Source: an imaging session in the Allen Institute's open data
# A motor cortex neuron that falls silent as its trial begins

For 22 minutes a mouse earned water with a single neuron in its motor cortex. Whenever that cell fired during a trial, a spout moved towards the mouth. The mouse succeeded on 4 of its first 10 trials and 69 of the next 81, which looks like an animal learning to fire a cell on command.

The cell itself suggests something else. The start of a trial silenced it. Its idle activity, recorded before the task began, would have brought the water about as reliably as its efforts did. Its largest gain was a return towards that idle level between trials, where firing only delayed the next chance to drink. Meanwhile four other cells in the same patch of cortex did almost exactly what the task required, switching on with each trial and off with each reward, but they had no control over the spout.

## The circuit and the task

The cells lie 125 µm deep in primary motor cortex, in the upper part of layer 2/3. Excitatory neurons in this layer combine sensory and frontal input, excite one another, compete through local inhibitory cells, and drive the deeper neurons that send commands out of the cortex. In this eight-month-old male mouse, excitatory neurons made the calcium indicator GCaMP6s, which brightens when a cell fires and fades over about a second. Activity is given here as percent brightening above baseline. A "burst" is a rise of at least 100% within about 0.4 s.

Twenty-two hand-picked cells were imaged about 19 times a second, for 3.5 minutes of rest and then for 91 trials. A trial began with the spout withdrawing and a tone sounding. Whenever the chosen cell, the conditioned neuron, exceeded about twice its baseline brightness, the spout stepped closer, with a delay of roughly 0.2 s. The mouse had 10 s to bring it 6 mm, and the next lick then released water. After a pause of several seconds, a new trial could begin once the neuron had been quiet for half a second. The rule stayed fixed throughout.

In other mice on this task, performance improves within tens of trials, the conditioned neuron gains more than most of its neighbours, and brief bursts do most of the work (Daie and colleagues, bioRxiv preprint, 2026). Bursts did the work here too. On successful trials 72% of the spout's steps came in the final second, and water followed the onset of the last burst by a median of 0.76 s.

Eight of the 22 cells carried nearly all the activity during the task, spending 17–59% of it above twice their baseline. The other 14 did so about 3% of the time or less. Seven of the active eight fell into two groups: four that I will call waiting cells, and the conditioned neuron with two partners. The eighth answered trial starts but belonged to neither group.

## Four cells stay on until the water comes

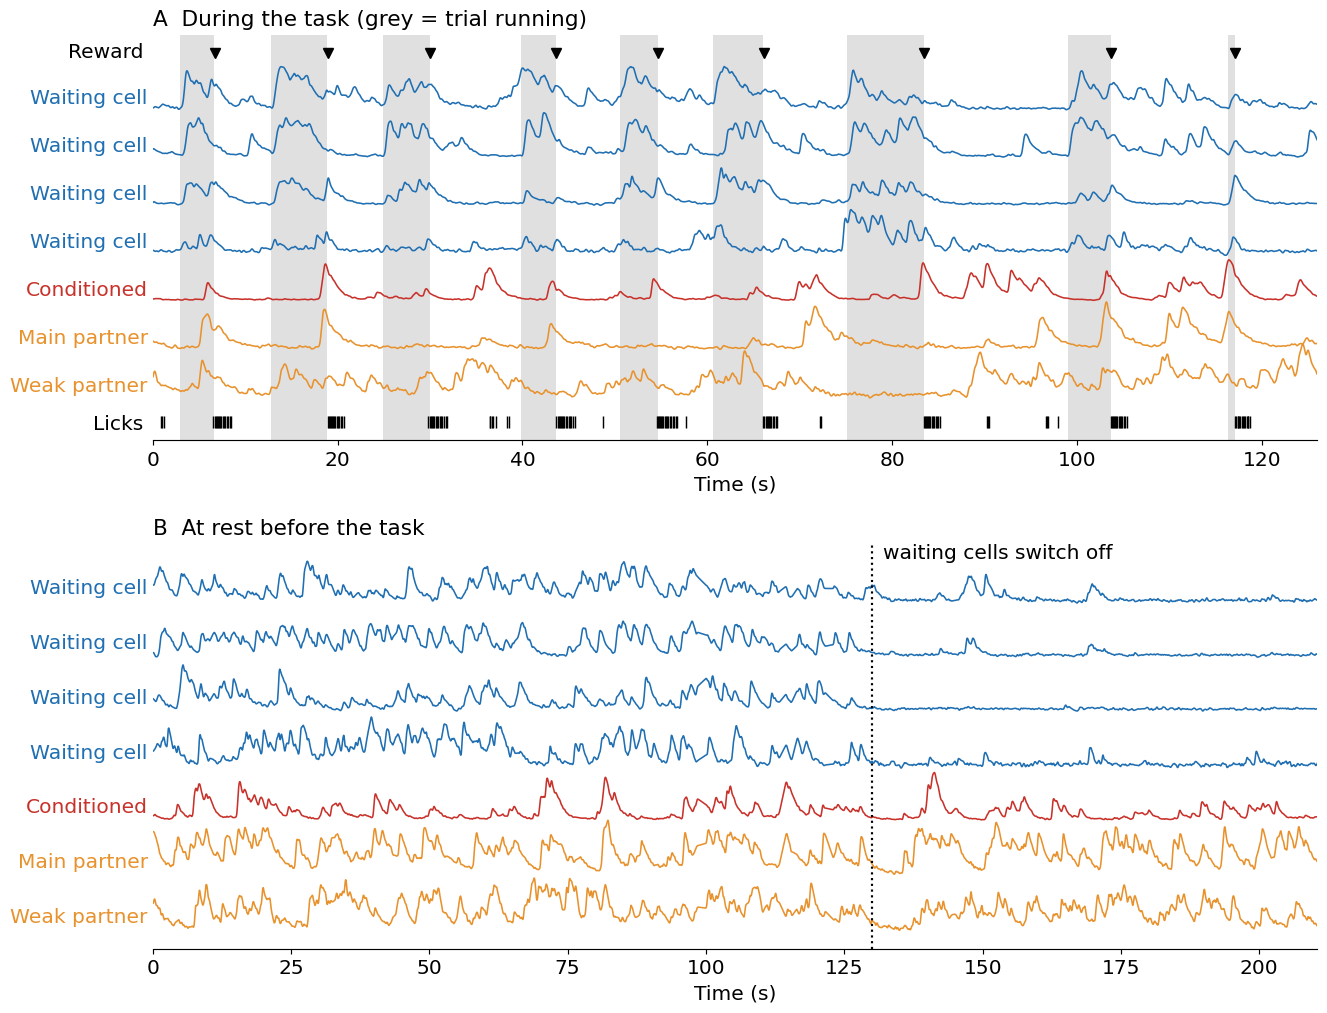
The upper panel shows two minutes of the task, with each trace scaled to its own range. The waiting cells came on as the spout withdrew, reaching half their peak in 0.24–0.62 s. As a group they responded on all 72 trials that followed a reward. They then kept firing for as long as the trial lasted, averaging 276% above baseline, against 50% in the pause after drinking.

Getting the water ended their activity; running out of time did not. From 2 to 3.5 s after a reward they had fallen to 62%. At the same delay after the 18 failed trials they still stood at 191%. No tone marked a time-out, so for the mouse the wait may simply have continued.

Very few cells were needed to read this state once it had settled. From half a second of activity, in stretches of the session held out for testing, the best single waiting cell told a running trial from a post-reward pause with 90% accuracy, where chance is 50%. All four gave 91% and all 22 cells gave 92%. Eight cells drawn at random gave 82%, and the 18 cells outside the group together gave 72%. The conditioned neuron, the only cell that mattered to the outcome, gave 56%.

Sustained firing of this kind is usually attributed to recurrent excitation within cortex and through the thalamus. Here it could represent expectation of water. It could equally represent a posture, or whiskers held out towards the absent spout. "Waiting" describes when the cells fire and leaves that question open.

## The same groups exist before the task begins

The lower panel shows rest, with no trials. The waiting cells fired together for the first 130 s, averaging 180% above baseline. Then all four stopped within a few seconds of one another, and they averaged 10% for the remaining 80 s. The readout built on the task classed 81% of the first period as "trial running" and none of the second.

The switch coincided with the largest brain movement of the rest period, as though the mouse had shifted its body. The cells had not slipped out of focus: the tissue returned to within a micrometre of its earlier position, and three of the four fired briefly again. Nor had every cell gone quiet. The conditioned neuron made 15 bursts a minute before the switch and 14 after it.

Finer relationships were also in place. The conditioned neuron's correlation with its main partner was 0.52 at rest and 0.47 in the task; with its weak partner it was 0.21 and 0.25. Across the 28 pairs of active cells, correlations at rest closely predicted those in the task (r = 0.93, p < 0.001 against shuffled cell identities). That figure mostly reflects the division into groups, and for the waiting cells it leans on one spontaneous switch.

A third partner, correlated with the conditioned neuron at 0.42 during rest, nearly dropped out in the task, falling from about nine bursts a minute to little more than one.

The day's task therefore did not build these groups. It set the timing of a state that the circuit could already hold for two minutes unprompted. Earlier training may have built them, since the mouse's history is not part of this record.

## The start of a trial silences the cell that must fire

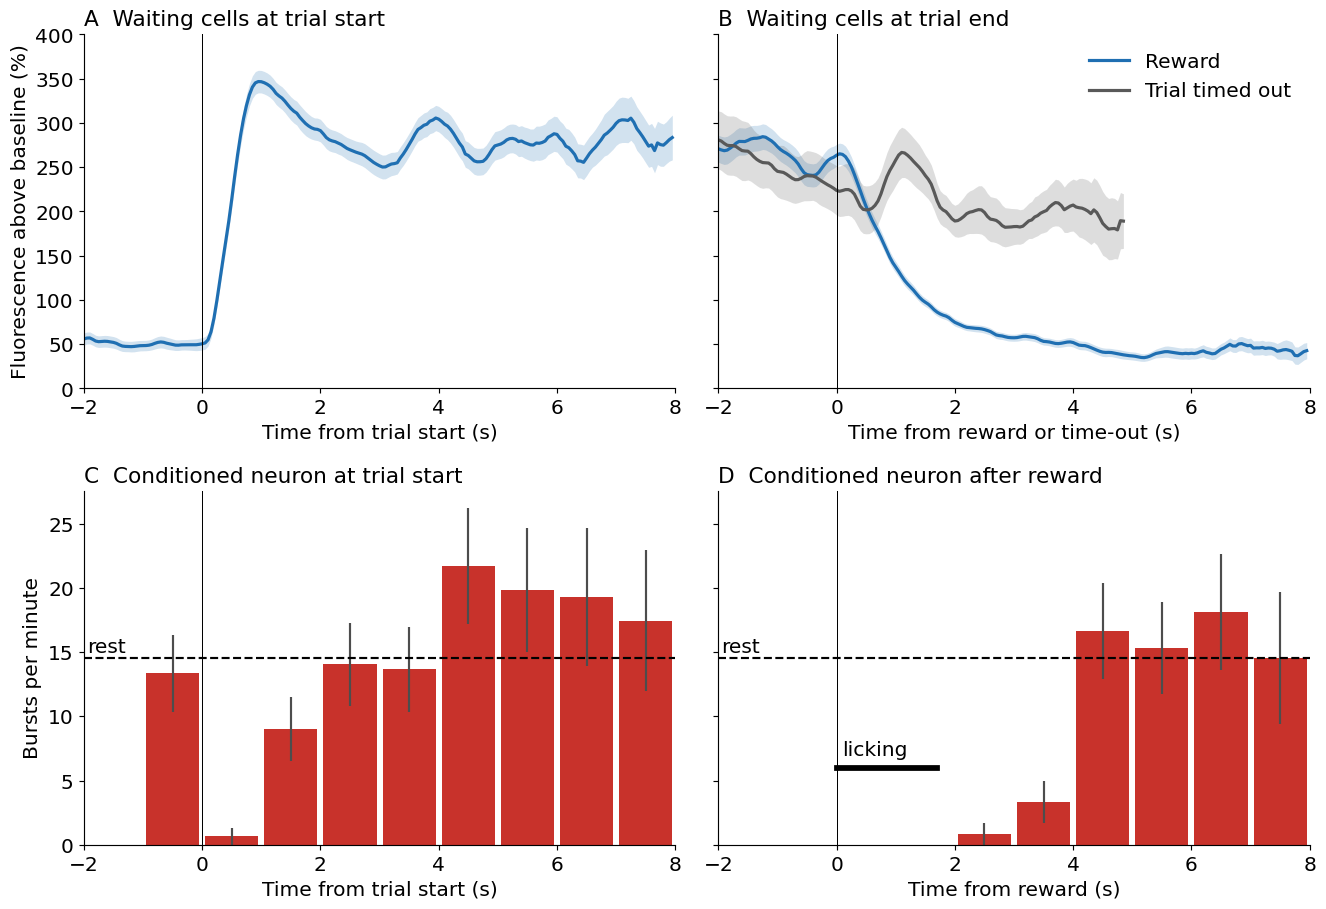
As the waiting cells came on (panel A), the conditioned neuron stopped (panel C). Across the session it began 20 bursts in the second before a trial started and only one in the second after. Its rate was about 5 bursts a minute over the first 2.5 s of a trial and 18 a minute thereafter, compared with 14.5 at rest.

The rule that the neuron must be quiet before a trial does not explain the gap. That quiet period ended just under a second before the start, and the cell was already bursting again in between. Equally quiet moments at rest were followed by about 17 bursts a minute, with no gap. The cost was considerable: only 14% of trials were completed within 3 s. This may be partly by design: Daie and colleagues deliberately condition cells that are lively but respond weakly to trial starts.

One possible mechanism is inhibition recruited by the trial's opening events, perhaps through the waiting cells; a withdrawal of excitation would look the same. There is a precedent in another task, where a cue briefly suppresses orofacial sensorimotor cortex and so helps mice withhold premature licks (Esmaeili and colleagues, Neuron, 2021). But the waiting cells cannot simply be holding the neuron down, because it resumed bursting while they were still highly active.

## Drinking silences it again, while rare cells mark the ends of the drink

After water arrived the mouse licked about seven times a second for a median of 1.7 s. The conditioned neuron began just one burst in the 3 s after reward in the entire session, and recovered to about its resting rate after 4 s (panel D).

The cell was not exhausted by its successful burst. Large bursts that earned nothing were followed by another within 1–3.8 s on 51% of occasions, and bursts at rest on 55%. For rewarded bursts the figure was 1%. The neuron was not a licking cell either. Only 6% of its bursts in the pauses after reward had a lick nearby.

Some of the nearly silent cells spent their few bursts here. One placed 7 of its 23 bursts at the start of drinking, where chance would give about one. Two others fired about 0.4–0.5 s after the last lick: 7 of 14 bursts in one cell and 11 of 43 in the other fell near the end of licking, against 0.9 and 2.8 expected. Only in the first did the timing clearly shift with the length of the drink. Each stayed silent for the great majority of rewards.

Drinking thus appears to be a third state of the circuit, which shuts down both active groups and whose beginning and end are occasionally marked by other cells. The end-of-drink bursts could be a rebound from inhibition, or could accompany swallowing or closing the mouth. Reward and sustained licking always came together, so their effects cannot be separated.

## During a burst, a partner often joins and the waiting cells pause

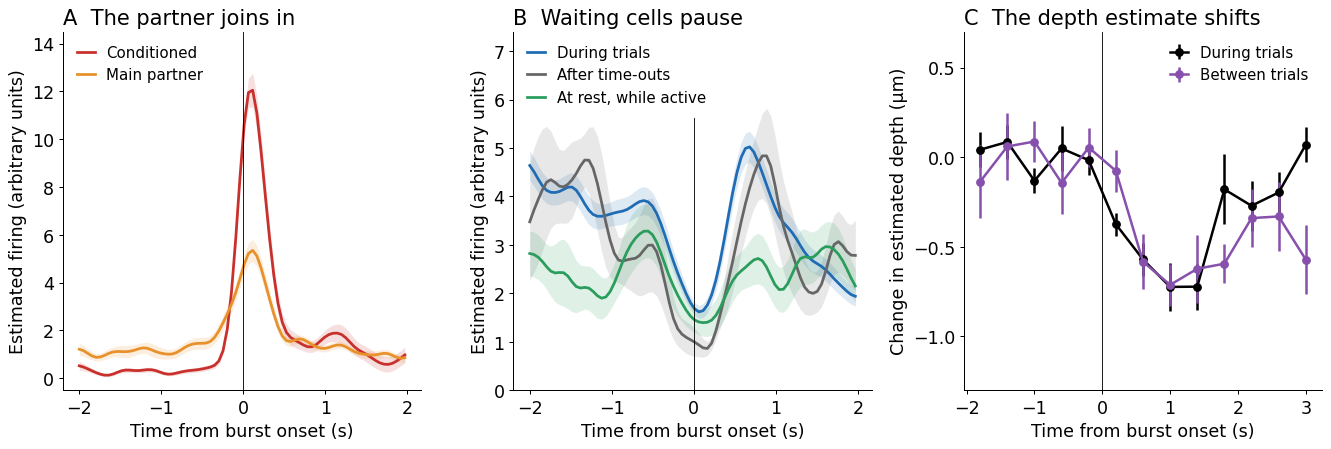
The conditioned neuron often had company. Its main partner burst within a quarter of a second of it on 46% of occasions in the task, against 10% by chance, and on 55% at rest, against 17%. Neither cell measurably led the other (panel A). They are distinct cells, since each often fired without the other and their moment-to-moment noise was unrelated.

At the same instant the three strongest waiting cells paused (panel B). Their firing, estimated by allowing for the indicator's slow fade, dropped to half of that at matched times in other trials. The dip appeared in 85% of 88 well-isolated bursts within trials and lasted about half a second. It began at or slightly before the burst, and before the spout moved. It also occurred after time-outs, when the spout was still, with a similar rebound, and more weakly at rest. It therefore does not depend on feedback from the apparatus.

There was little earlier warning. The other seven active cells predicted a burst a quarter to three-quarters of a second ahead only weakly, scoring 0.64 on a scale where 0.5 is chance and 1 is perfect. Among these cells, the act that wins the water looks like an abrupt switch. Shared input to the conditioned neuron and its partner, together with inhibition of the other group, would produce this pattern, though no connections were measured.

## Bursts may come with a small shift of the brain

During the task, the microscope's running estimate of focal depth tracked the conditioned neuron more closely than any other cell, with a correlation of magnitude 0.65. At rest the figure was 0.46, and both partners matched it. The tissue appeared to move about 0.7 µm with a burst, both within trials and between them (panel C).

The shift was far too small to have faked the bursts. The quiet cells changed brightness by only about 3% or less per micrometre, while the median burst was a rise of 310% with the indicator's usual slow decay.

The shift peaked about a second after the burst began, but depth was reported only every 1.2 s, too coarsely to say which came first. The burst may belong to a small movement or change of posture, which would also explain why the waiting cells are interrupted. Alternatively, blood volume may change, or a very bright cell may bias the estimate itself: bursts of the main partner alone came with almost no shift. Whether the mouse used its body to drive the neuron remains open.

## Performance rose, but idle activity would have been enough

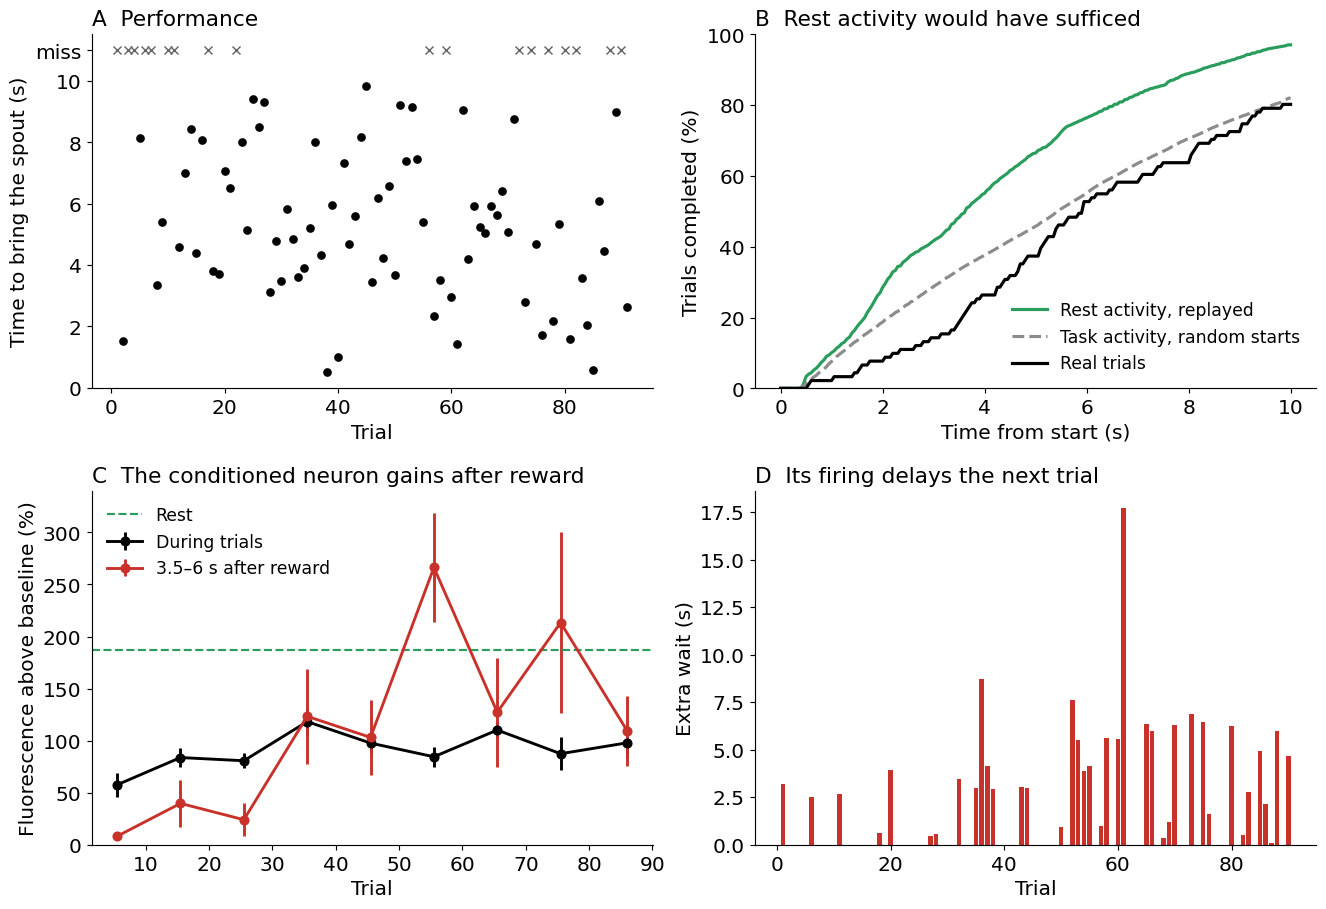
The improvement was real (panel A). After six failures in the first ten trials, the mouse won 46 of the next 51, including 33 in a row, and then 23 of the last 30. The neuron's mean activity during trials rose from 57% above baseline in the first ten to 93% afterwards.

At rest, however, it had averaged 187%. The threshold for moving the spout sat at its median resting brightness, so the idle cell exceeded it half the time. Played through the same relationship between brightness and spout speed, resting activity would have completed 97% of trials, with half done by 3.6 s (panel B). The real mouse completed 80%, with half done by 5.9 s. Task activity played from random starting points completed 82%, so the cell's timing relative to real trials gave little or no advantage.

These figures are approximate. The replay reproduced the outcome of 84 of the 91 real trials and was slightly generous, predicting 86% success. Allowing for the cell's slightly dimmer baseline during the task lowers the resting figure to 89%, no longer a clear lead. Rest supplied only about twenty trials' worth of time, and the cell may have been chosen because it was lively then.

The simplest reading is that entering the task suppressed the neuron and that much of the improvement was recovery. Its two partners fit this picture: both were dimmer in the early trials than at rest, and both later regained some of the loss. After the tenth trial, the neuron's burst rate beyond the initial silence was 19 a minute, not reliably above rest.

One observation suggests more than recovery: the silence itself shortened late in the session. A burst came within the first 2.5 s on 13 of the last 30 trials, against 6 of the first 61. That could be the beginning of true cued control, although failures became more common over the same period.

## The largest gain came when it was useless

From about the thirtieth trial, the conditioned neuron began to fire strongly once the drink was over (panel C). Its activity 3.5–6 s after reward rose from 27% above baseline in the first 30 trials to 150% in the rest, a more than fivefold rise that still did not exceed its resting level. Over the same periods its activity within trials went from 73% to 98%. The comparison is uneven, because success ends a trial and the winning burst fades outside it. Counted by their onsets, 53% of the neuron's bursts fell within trials, which took up 43% of the session.

The gain was selective. In that post-reward window the conditioned neuron rose by 123 percentage points, its main partner by 105 and its weak partner by 61. No other cell rose by more than 20. The weak partner's overall activity stepped up abruptly at trial 28. Drinks became shorter as the session went on, but the neuron's gain was still more than threefold when timed from the last lick, and it survived removal of the background signal shared across cells.

This firing had a price, because the next trial waited for the neuron to fall quiet (panel D). The average extra wait grew from 0.5 to 2.4 s and once reached 18 s. In total it consumed 157 s, or 12% of the session. Daie and colleagues also report lengthening pauses, which they link to elevated activity after reward. In this cell the delay came from fresh bursts after several seconds of silence.

Reward may have strengthened the whole small group, or the action it belongs to, without specifying when it should fire. But since none of the three exceeded its resting level, they may simply have resumed their idle habits between trials as thirst or alertness waned. There was no unrewarded comparison session to tell these apart.

## What this session adds

These are 22 selected cells in one mouse on one day, so the proportions do not describe motor cortex at large. Body movement, whisking and pupil size were not examined here, and the signals include some light from surrounding tissue. The pause between trials also contained a slot reserved for light stimulation. No light was detectable in the signals, and the slot's varying length did not predict when the neuron resumed firing.

Within those limits, the session shows that a conditioned neuron can come with existing commitments. This one had partners, fell silent at the start of a trial and during drinking, and burst in the brief pauses of a group that marked the wait for water. Those pauses and two partnerships carried over from rest into the task. Over 22 minutes, how much its group fired changed far more than which cells fired together.

